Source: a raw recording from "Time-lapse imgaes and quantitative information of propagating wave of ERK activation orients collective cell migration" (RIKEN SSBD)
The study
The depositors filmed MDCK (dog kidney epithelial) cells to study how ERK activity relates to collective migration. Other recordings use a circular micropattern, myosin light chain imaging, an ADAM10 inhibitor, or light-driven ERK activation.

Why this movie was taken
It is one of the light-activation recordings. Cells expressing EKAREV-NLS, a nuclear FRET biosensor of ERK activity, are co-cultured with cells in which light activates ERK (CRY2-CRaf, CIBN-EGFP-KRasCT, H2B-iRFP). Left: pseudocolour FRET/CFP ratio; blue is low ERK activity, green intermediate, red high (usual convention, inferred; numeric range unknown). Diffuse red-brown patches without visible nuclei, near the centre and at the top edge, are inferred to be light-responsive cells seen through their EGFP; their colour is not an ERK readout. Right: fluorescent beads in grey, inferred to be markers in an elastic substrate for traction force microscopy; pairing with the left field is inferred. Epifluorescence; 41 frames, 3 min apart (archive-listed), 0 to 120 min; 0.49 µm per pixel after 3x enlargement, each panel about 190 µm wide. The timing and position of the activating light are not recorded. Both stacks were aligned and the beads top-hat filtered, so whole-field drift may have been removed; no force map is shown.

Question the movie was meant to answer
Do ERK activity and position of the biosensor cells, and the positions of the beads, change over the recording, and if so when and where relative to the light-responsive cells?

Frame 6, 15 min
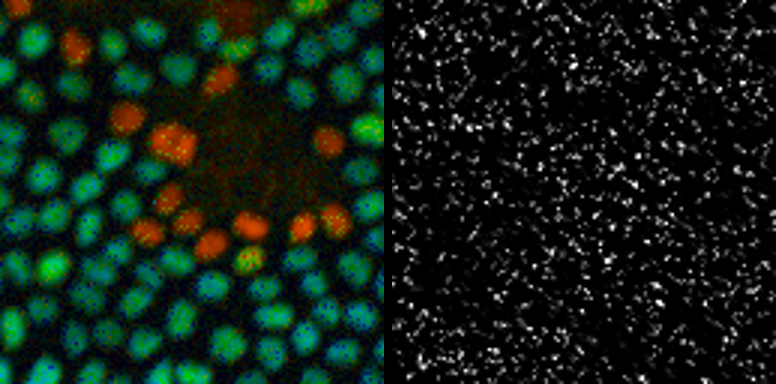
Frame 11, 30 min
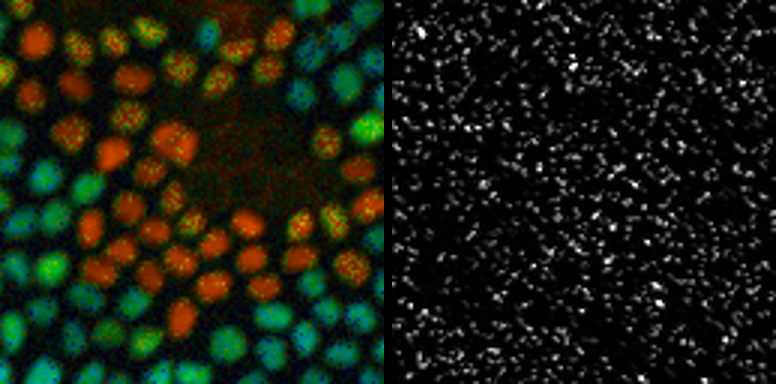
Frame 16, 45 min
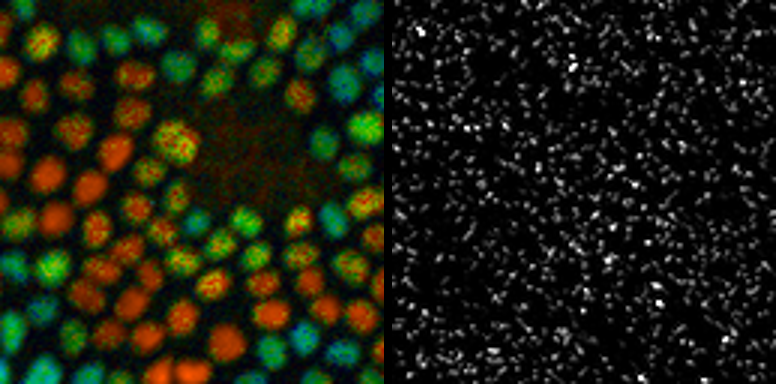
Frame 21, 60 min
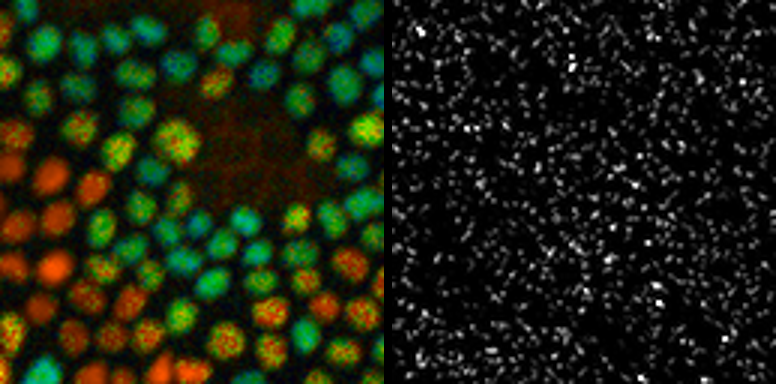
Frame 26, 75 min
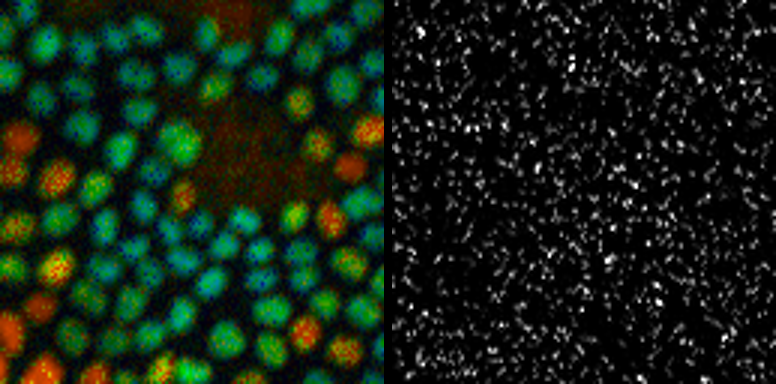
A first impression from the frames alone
Where two waves meet, cells activate ERK but barely move: direction may matter more than activity. Seen: upper-left cells become as active as lower-left ones from 15-30 min, with activity starting both at the corner and at the island border and then merging. My earlier tracking notes found that most upper-left nuclei barely move, while lower-left cells, crossed by a wave from one side, creep toward the island and have the largest bead displacement beneath them. Known: in wounded MDCK sheets cells move against the wave. Inference: opposed waves could give conflicting cues and cancel net movement, a natural control showing that ERK activation alone is not sufficient. Different adhesion, crowding or attachment to off-field light-responsive cells could also hold these cells still.

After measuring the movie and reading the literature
Cells where ERK waves meet still move
Upper-left cells that switch on ERK from two sides were thought to stay still, but 9 of 11 tracked ones crept more than 3 micrometres, so this one field gives no good evidence that meeting waves cancel movement, although only two of those cells clearly sat between waves.

Said first: the decisive test, two light-driven waves launched at each other, cannot be run on these files, and only 2 of 11 upper-left cells clearly sit between waves. The claim that fails here is the observation it rests on.

A patch of light-responsive MDCK cells sits in a sheet of ERK-reporter cells. The first reader proposed that upper-left cells, activated from both patch and corner, become as active as lower-left cells yet barely move, because opposed waves cancel.

The ERK part holds. Nuclei switch on at the island border at about 11 min, near the corner at 13-16 min, and between them at 22 min. All 11 upper-left and all 25 lower-left nuclei became active. That the corner wave comes from off-field light-responsive cells is untested.

The movement part fails. From 15 to 75 min, 9 of 11 upper-left nuclei moved over 3 um, against 13 of 25 lower-left; medians 5.7 and 3.0 um, not significantly different. Other outlines, time windows and optical flow give the same order. Lower-left cells level with the lower island moved most (7.6 um, n=11), not distinguishable from upper-left; this may have drawn the eye. Still cells do exist: cell 42, and most of the five just above the island.

The bead part holds: 1.26 um lower-left, 0.50 um upper-left. Nuclear and bead displacement do not go together here; without a force map I do not read this as traction.

Could meeting waves matter anyway? In this movie some raw correlations say yes (4 of 27 settings; also), but 26 of 27 are not significant after allowing for activation time and distance. In Figure1G the assay recovers movement against the wave. There, 47 of 64 events between waves moved over 3 um, against 70 of 93 others, with no relation to distance after allowing for radius. Against me, movement toward earlier neighbours roughly halves there, partly by construction.

Could processing have produced this? The movie is a pseudocolour excerpt, enlarged threefold and aligned by the depositors. Alignment could remove whole-field motion but not reverse a difference between regions; rotation was not tested. Colour saturation could hide differences in activity. Selecting one field leaves it unreplicated.

The ordinary account, inferred, is that cells drift toward the activated patch behind an outward ERK wave, as PMC9573968 summarises; whether wave or pull drives it is untested. No opened passage reports wave collisions, and the source paper was not accessible. I score it low.

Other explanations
1. Opposed waves cancel movement (first reader). The needed test, light-driven waves launched at each other, cannot be run here, and only 2 of 11 upper-left cells (42, 3) have a high convergence index, one slow (2.8 um), one not (6.4). For: 4 of 27 raw correlations at p<0.05 plus rho=-0.46, p=0.01 (left) and -0.29, p=0.04 (all); colliding vs single medians 2.4 vs 3.6 um, p=0.08. Against: 26 of 27 partial correlations (activation time, distance) are not significant, though most are negative (settings overlap, so not independent). In Figure1G, convergence is not related to distance moved after allowing for radius (rho -0.03 to -0.06, p 0.25-0.56). About 10%.
2. Earlier activation or proximity. For: activation time vs displacement rho=-0.51, p=1e-5, confounded by the fixed time window. About 50% as a contributor.
3. Pull by the island. For: inward arrows. Not separable from wave direction; about 40% as a contributor.
4. Crowding: upper-left is looser (25.7 vs 21.5 um spacing), so it should not hold cells still; it could instead help them move. 10%.
5. Drift or alignment: median field displacement -0.3/+0.1 um, far below 5.7 um; earlier alignment by the depositors hides any absolute whole-field motion. 5%.

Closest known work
Nearest opened: PMC9573968 (review, passages), summarising Aoki 2017 and Aikin 2020: neighbours of ERK-activated cells migrate toward them. Same: inward movement toward an activated patch. Differs: no colliding waves in passages read. Nothing is left as new in the main movie.
PMC7892579 (passages): cells move opposite to the ERK wave; removing the friction effect in the model abolishes net migration. So activity without net movement is already modelled, but for a single wave; no collision passage found.
PMC12782426 (passages): spatial gradient and rate of change of ERK predict cell acceleration, close to the 'direction more than level' idea; no collision passage found.
PMC8548211 and PMC12377714, passages opened: ERK waves in migrating MDCK; no collision passage found.
Hino 2020 and Boocock 2020 are cited in a check, not read; Aikin 2020 only through a check.

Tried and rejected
Main movie: wave coherence or gradient vs displacement, no relation (rho 0.05, -0.19); onset-aligned 30-min displacement 3.2 vs 2.3 um, p=0.25; convergence index over three lags and three radii, not robust (a check was a failed run). 
Figure1G results against my reading: higher coherence goes with more against-wave movement (rho 0.23-0.29) and slightly more distance (0.11-0.14; medians 5.5-5.7 vs 6.8-7.1 um); convergence vs distance is weakly negative at 50 and 65 um (cell-bootstrap intervals -0.19 to 0.00 and -0.21 to -0.04). These weaken once radius is allowed for and vanish in the inner half for distance, but not for the toward-source component (rho -0.16 to -0.21). Null by shifting event times: toward-source -0.13 vs real 3.86 um, so the assay finds a known effect.

